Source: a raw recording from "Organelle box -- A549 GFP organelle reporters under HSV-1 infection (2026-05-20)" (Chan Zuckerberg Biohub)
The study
Live A549 human lung adenocarcinoma cells, each well carrying one GFP-tagged organelle marker, were left uninfected or infected with mCherry-tagged herpes simplex virus 1 (HSV-1) at MOI 3 and filmed by spinning-disk confocal.

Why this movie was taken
It is one uninfected control field (well D4; 9 fields) for the EEA1 marker, to compare with 14 infected fields in well C4. Nobody chose it for its content, so it may be uneventful. Four panels show one field: top left, GFP-EEA1 (early endosomes), a maximum projection that may not span the cells' whole depth; top right, label-free phase reconstructed from brightfield, one plane; bottom left, the virus's mCherry channel, one plane; bottom right, Hoechst (DNA), one plane. There are 8 frames, 3 h apart, from 0 to 21 h after virus was added to the infected wells; 0.349 µm per pixel. Cells can move, divide or detach unseen between frames. Fluorescence has fixed contrast with gamma 0.7, and the brightest parts can saturate. No bleaching, drift or focus correction was added. Fields of one well may overlap and are not independent replicates.

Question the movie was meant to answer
How do early endosomes, nuclei and the cell layer look over 21 h without virus, as a baseline for the infected wells?

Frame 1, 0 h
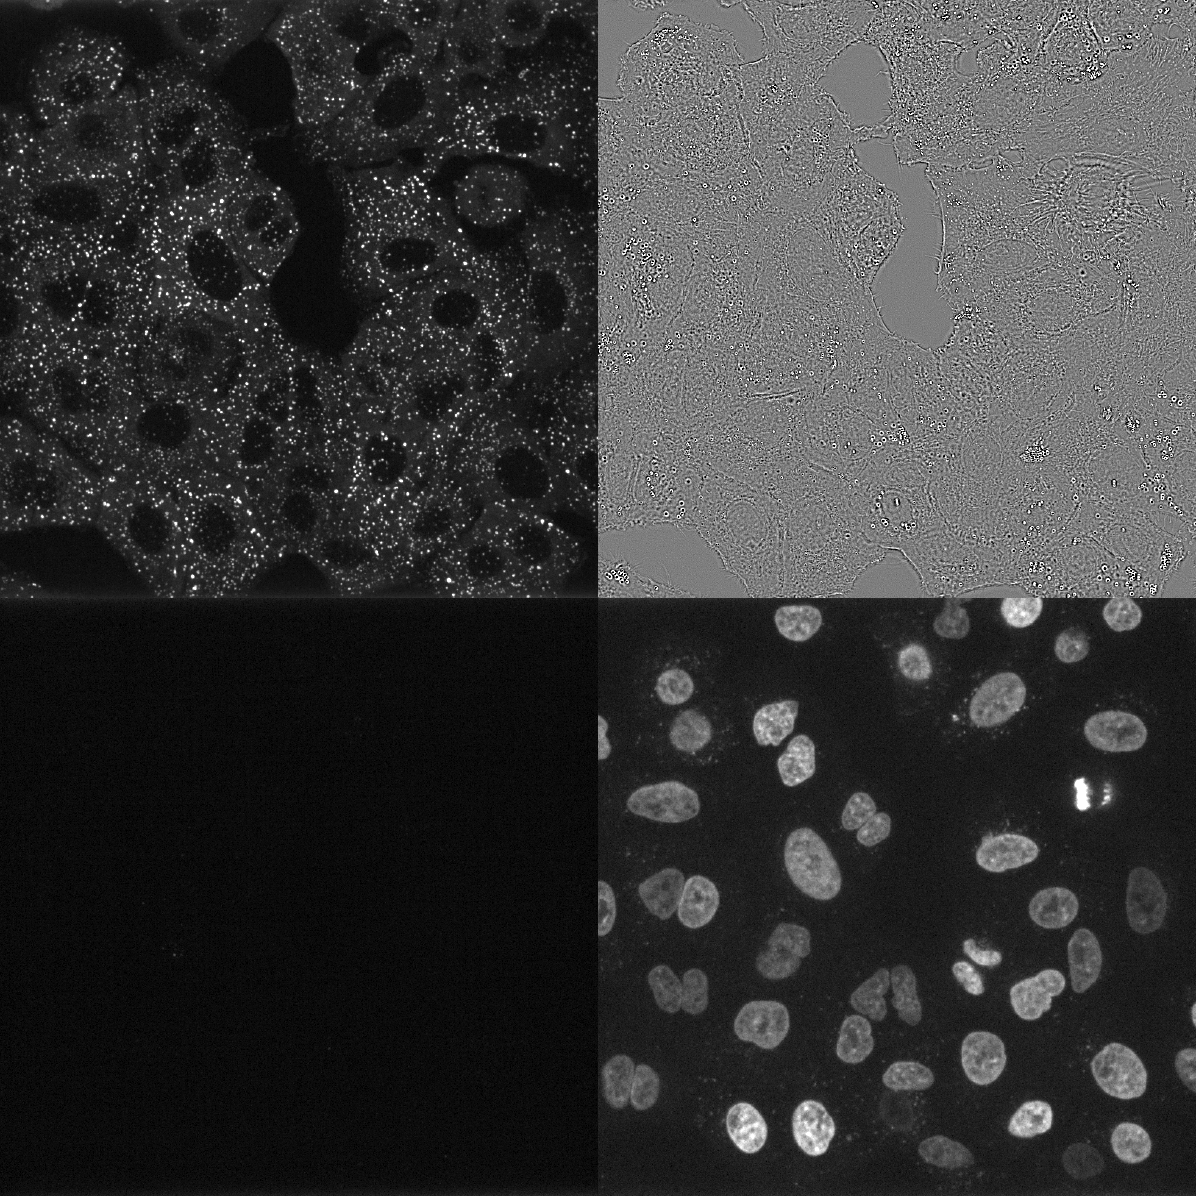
These A549 cells form a flat epithelial sheet, nearly confluent but with a few cell-free gaps. EEA1 is a tether that Rab5 and the lipid PI3P recruit to early endosomes, where it helps incoming vesicles dock and fuse before cargo is recycled or sent on to lysosomes. GFP-EEA1 therefore reports both membrane-bound protein, as puncta, and an unbound cytosolic pool, as haze. The infected wells ask whether HSV-1 disturbs this compartment; this field shows what time, growth and imaging do without virus.

At the start the endosomal system looks well populated: nearly every cell carries many discrete puncta spread through its cytoplasm, over a faint haze that is weaker in the nuclei. The mCherry channel is essentially blank, as expected without virus. Most nuclei are smooth interphase ovals, and some lie in close pairs, which could be recent sisters, binucleate cells or neighbours.

The cells are also cycling. One has rounded up, anchored by radiating retraction fibres, with its DNA condensed into a bright bar beside a smaller, fragmented-looking set. This is probably anaphase with one set partly out of the single Hoechst plane, though a metaphase plate with misaligned chromosomes is possible. A small, bright, compact pair of nuclei elsewhere probably marks a division just finishing.

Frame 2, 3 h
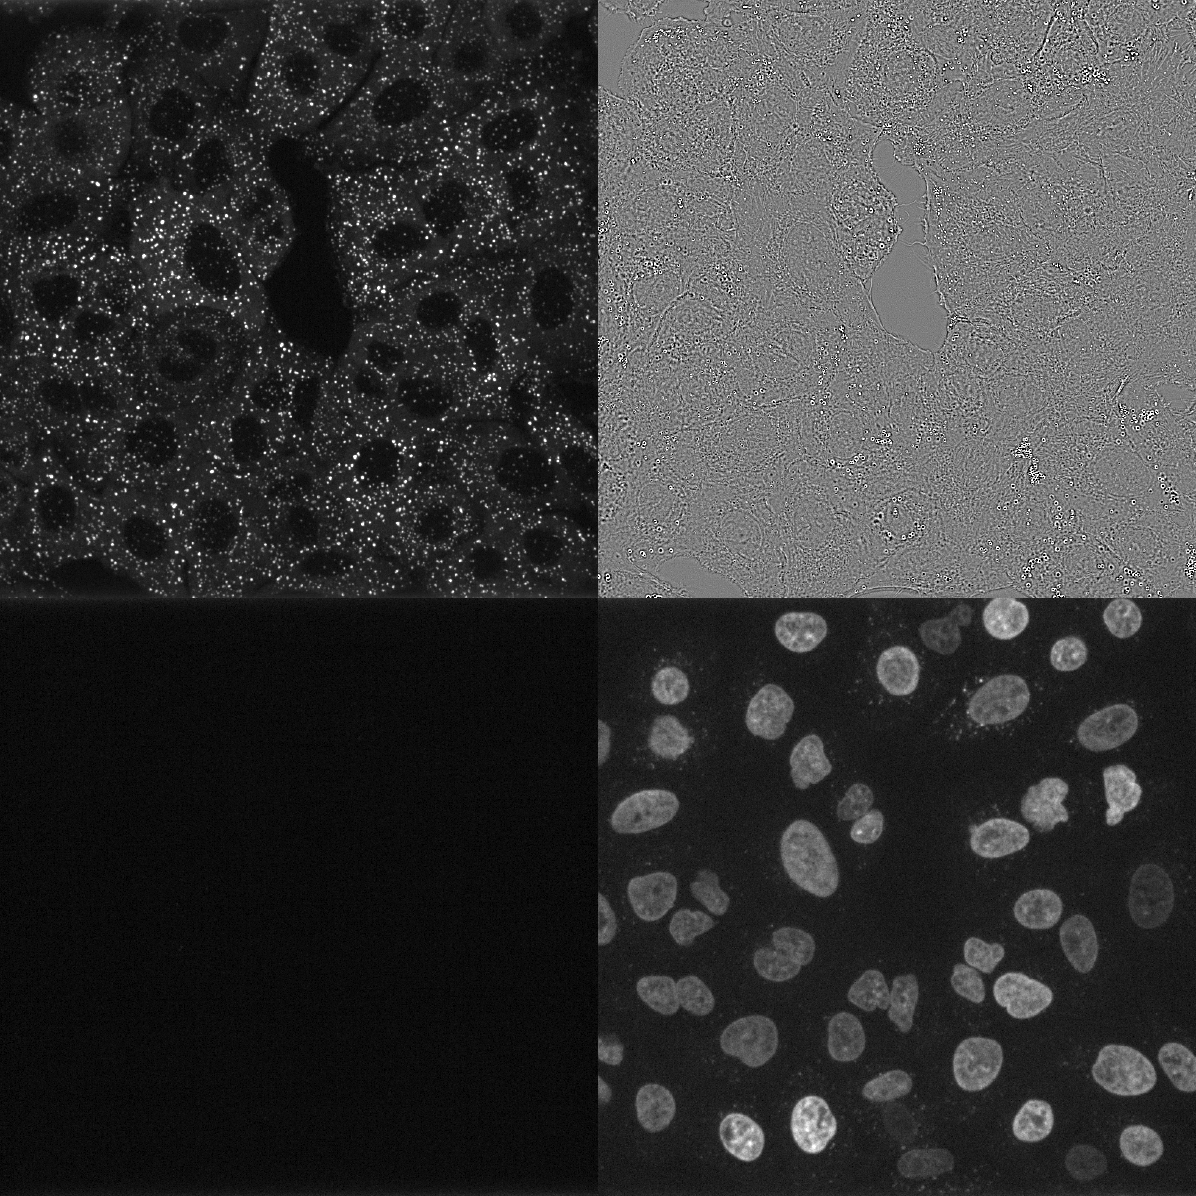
The cell caught in mitosis has finished dividing, supporting the anaphase reading. Where its condensed DNA lay there are now two separate, decondensed nuclei, and the mother's retraction fibres are gone as the daughters have flattened into the sheet. Both nuclei are lobed, probably because their envelopes re-formed around uneven chromosome masses and have not yet smoothed out in early G1. The rounded mother already carried discrete EEA1 puncta, somewhat sparser than its neighbours' (about 5.6 against 7.4 per 100 µm²) over a slightly brighter haze. Between the daughters the puncta are as dense as in the surrounding sheet, so the endosomes probably passed through division as separate organelles and re-dispersed as the cytoplasm spread. The smaller compact pair has also enlarged and dimmed, as expected after recent division. At left, one of two touching interphase nuclei has become two small ones, so a whole division probably fits between frames.

The sheet is closing its gaps. A cell at the upper end of the central gap has spread across the free space, its nucleus now broader and flatter-looking; the gap shrinks from about 2,100 to 1,300 µm², and the lower-left gap has narrowed. Lamellipodial crawling probably drives this, though three-hour sampling cannot show it.

EEA1 puncta otherwise stay abundant and scattered, and mCherry remains blank.

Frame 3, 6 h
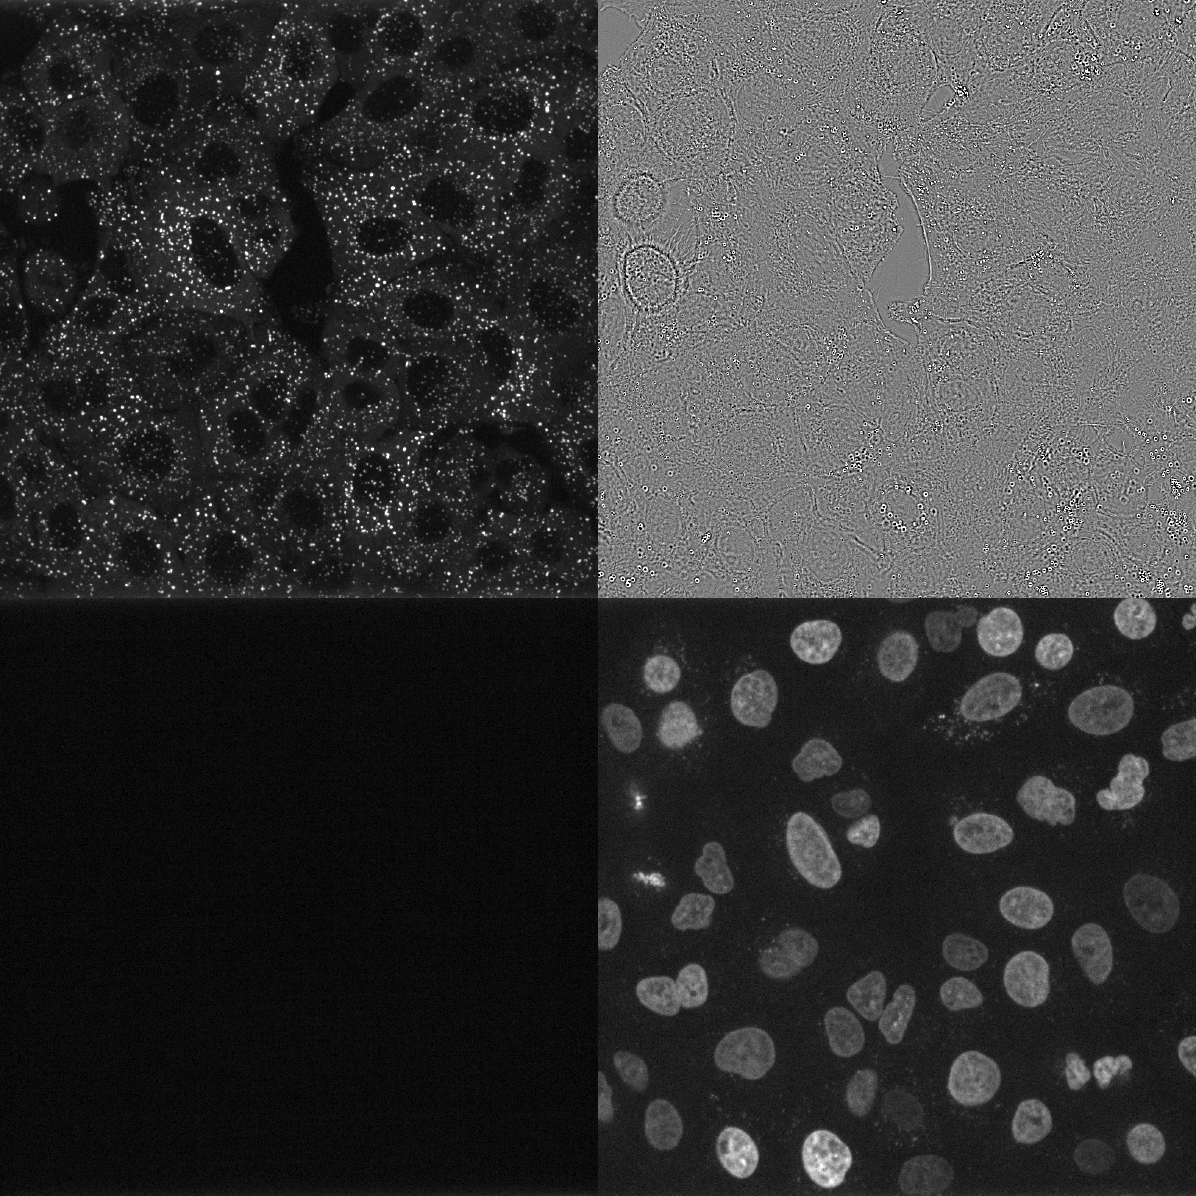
Proliferation dominates this interval. Two neighbouring cells at the left edge have left interphase: their oval nuclei are replaced by small, intensely condensed chromosome masses, and both cells have rounded up, leaving retraction fibres and bared substrate around them. Mitotic cortical tension and loss of focal adhesions probably drive this; in other cells CDK1–cyclin B1 removes the integrin activator kindlin at mitotic entry (PMC9106588). The lower cell's bar suggests a metaphase plate; the upper one's stage is unclear. Both keep discrete EEA1 puncta at densities close to their neighbours', over haze no brighter than the sheet's. Early endosomes therefore stay EEA1-positive in these mitotic cells, and the brighter haze of the first mitotic cell is not a general feature of rounding. Rounding may still hide some endosomes above or below the projected depth.

At lower right, a large nucleus has become two small, lumpy ones, so a whole division probably passed between frames. A small central pair has smoothed and separated, as expected in G1. The two nuclei at right that formed from the 0 h mitosis are still lobed, so their distortion has outlasted nuclear re-formation and is not just a brief early-G1 stage.

The central gap has narrowed to about 850 µm², while a slit persists above it. Interphase puncta remain abundant and mCherry blank.

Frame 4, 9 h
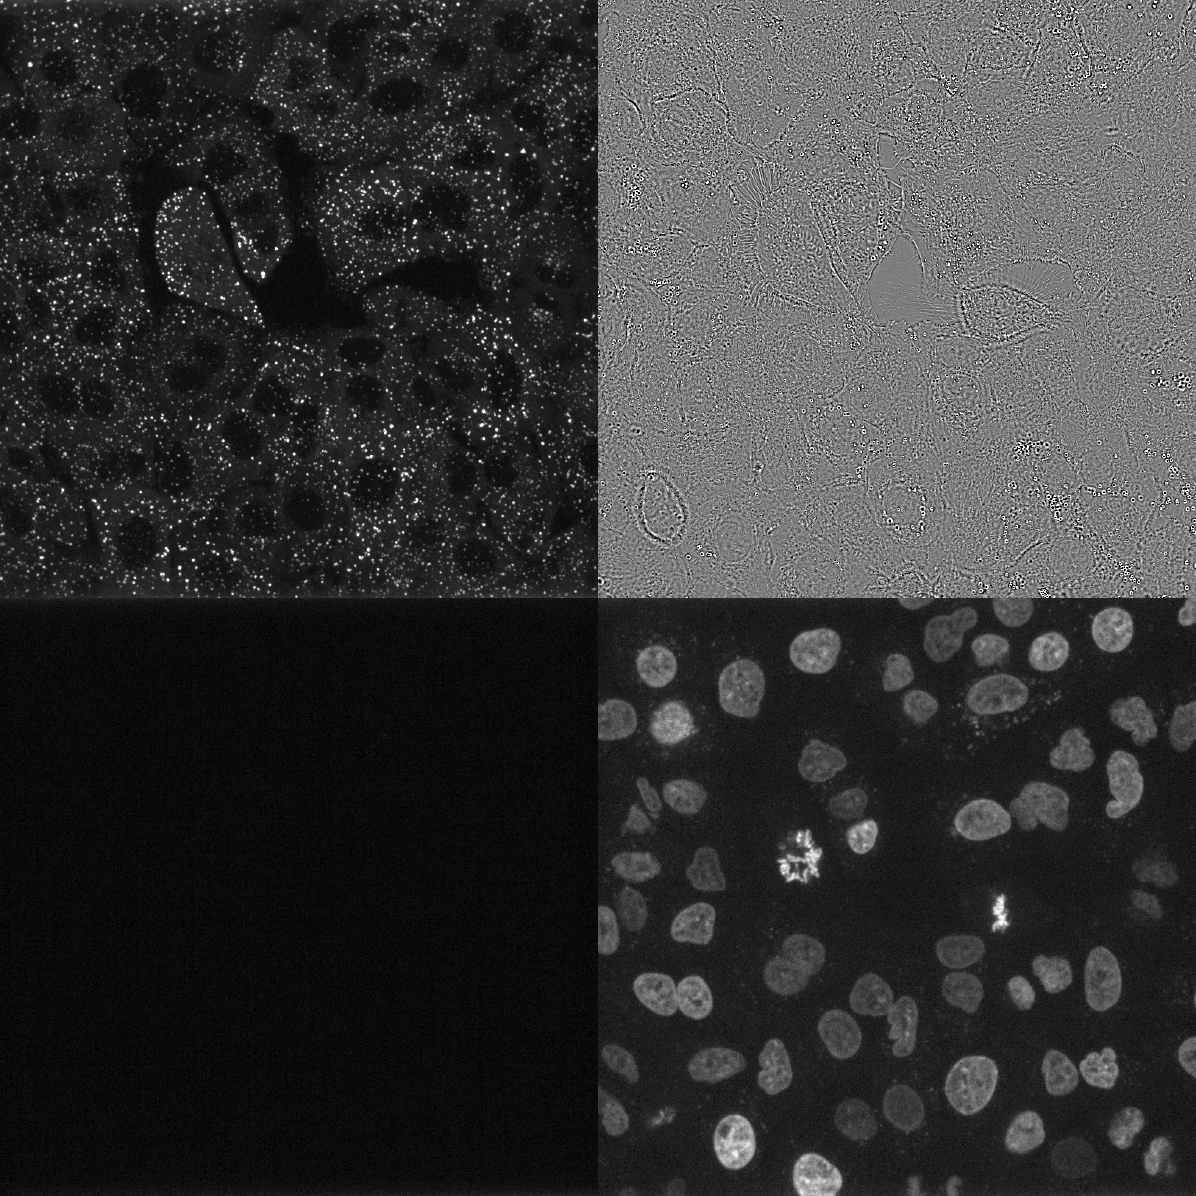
The sheet is in a burst of division. Both cells in mitosis at 6 h have finished, leaving a cluster of small, decondensed, irregular nuclei at the left edge; the upper cell's site holds one thin, elongated and one ragged nucleus, suggesting an uneven division. Several large interphase nuclei, including one below the right end of the gap, have each been replaced by two smaller ones, so whole divisions probably passed between frames.

At least four more cells have now entered mitosis. The large cell left of the central gap has condensed its oval nucleus into a ring of separate chromosomes, typical of prometaphase, as spindle forces arrange them. A cell right of the gap has a metaphase-like plate. A rounded cell at lower left shows only faint condensed DNA, probably mostly outside the Hoechst plane. At the lower border, two parallel chromatin bars, cut by the field edge, are probably the separating sets of an anaphase or telophase cell.

The prometaphase cell has bright GFP-EEA1 haze and still carries many puncta, so endosomal EEA1 is not simply lost at mitotic entry. Its haze was at least as bright in interphase at 6 h, so it probably reflects this cell's reporter level or thickness rather than mitosis; the metaphase-like and lower-left cells have haze close to their neighbours'. Retraction by the dividing cells has reopened substrate in patches of about 400 µm², with fibres spanning it, so gap closure is not steady. mCherry remains blank.

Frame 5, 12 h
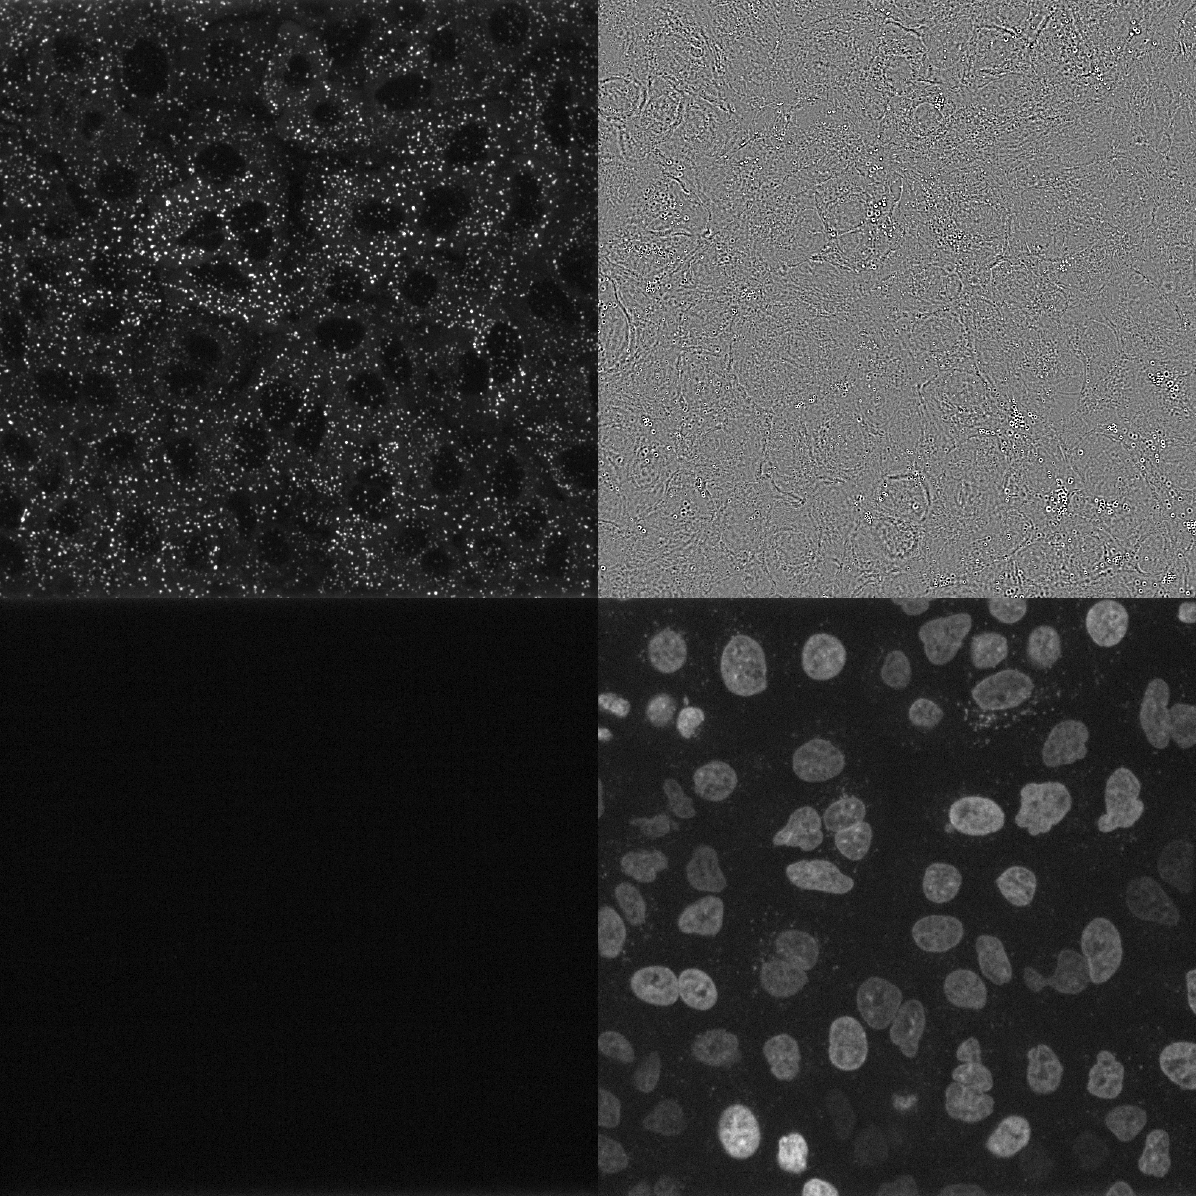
The sheet has closed its central gap as the cells around it divided and re-spread. The prometaphase and metaphase cells beside it have each been replaced by a pair of decondensed nuclei, so both probably progressed through anaphase and returned to G1. Their daughters have flattened, and neighbours may also have crawled inward. Little bare substrate remains beyond a thin EEA1-poor slit of under 100 µm². The former prometaphase cell's daughters carry abundant puncta, about as dense as in the surrounding sheet, and their haze is still above it. The mother was haze-rich before mitosis too, so the daughters have probably inherited its higher reporter level, and nothing here requires EEA1 to leave and rejoin membranes during division.

At upper left, a bright, granular nucleus has become two small ones, probably after another division. Near the bottom, a cell has newly rounded beside a similar profile, with a small condensed DNA mass between faint nuclei; it may be in late mitosis with its other chromosome set out of plane. A large oval nucleus nearby is now a stack of three lobes, perhaps overlapping daughters or an uneven division. mCherry remains blank.

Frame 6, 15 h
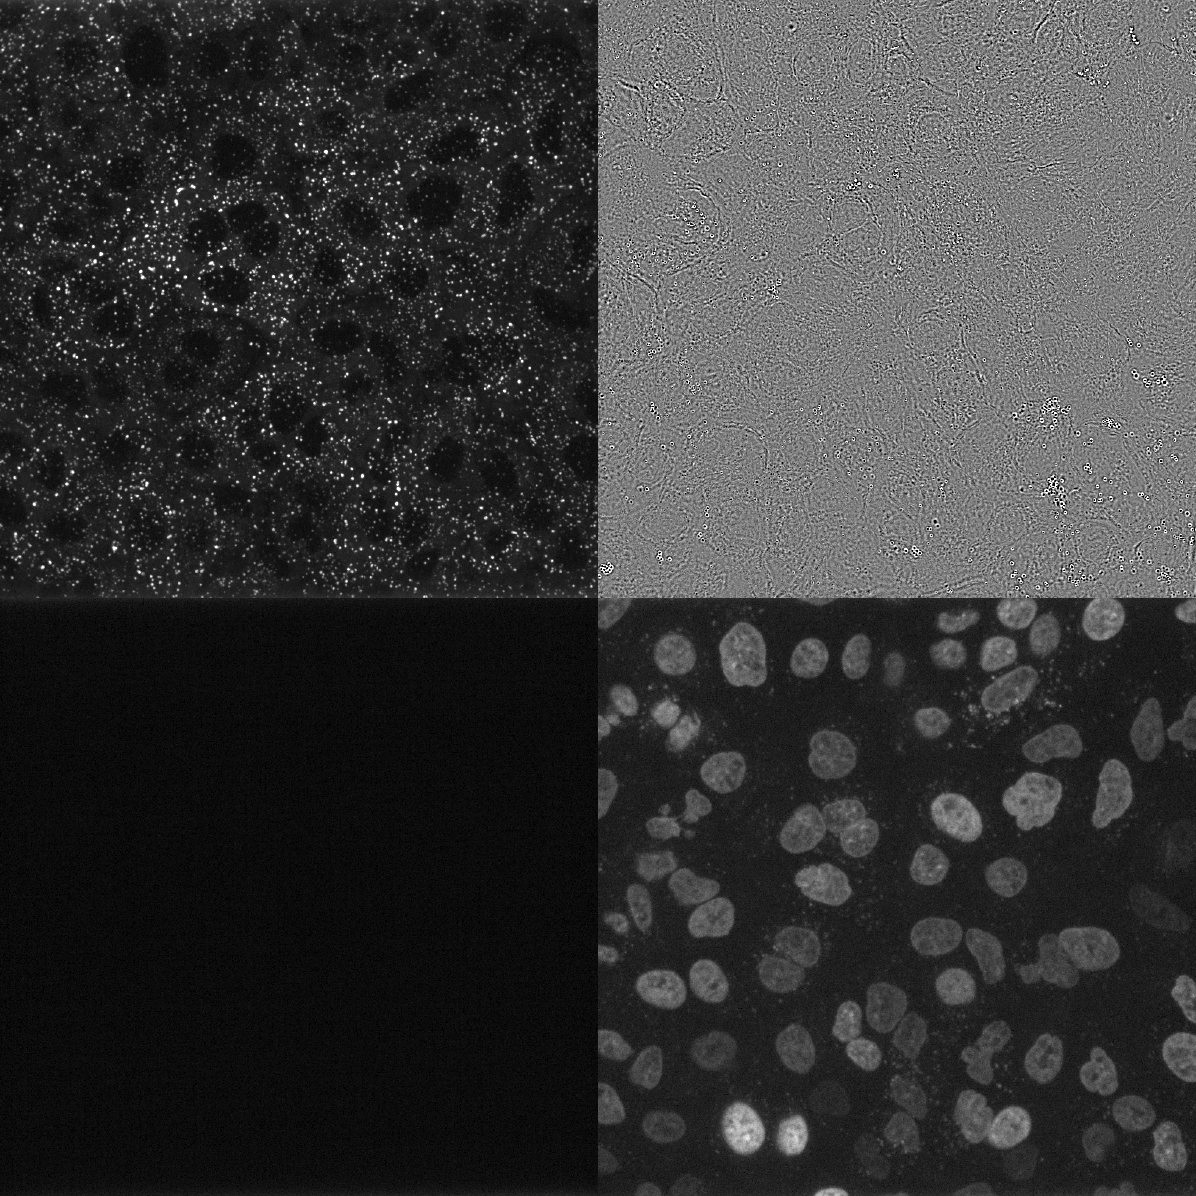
The sheet keeps proliferating, though I see no clear mitotic figure in the Hoechst plane now. Three oval nuclei (upper left, top right of centre and lower centre) have each been replaced by two smaller ones, and probably one at the left border too, so whole divisions probably passed between frames. The late mitosis near the bottom has finished: its condensed mass has given way to two dim, decondensed nuclei, and the rounded outlines have flattened. The three-lobed stack has come apart into a dumbbell-shaped nucleus and a separate one, favouring overlapping daughters, one still misshapen. The lull may only reflect sparse sampling of a short phase.

The thin slit has filled with EEA1-bearing cytoplasm, so the sheet is now almost continuous. Beside it, a hazy pair of cells with small nuclei stands out less sharply from its neighbours; their mother was already haze-rich before dividing, so this haze marks a cell lineage rather than mitosis. Interphase puncta remain abundant, with the brightest left of centre.

Specks of Hoechst persist around one upper-right nucleus and are now also visible around nuclei near the bottom, possibly dye in acidic vesicles or ingested DNA. With mCherry blank, they show that extranuclear Hoechst signal need not mean infection.

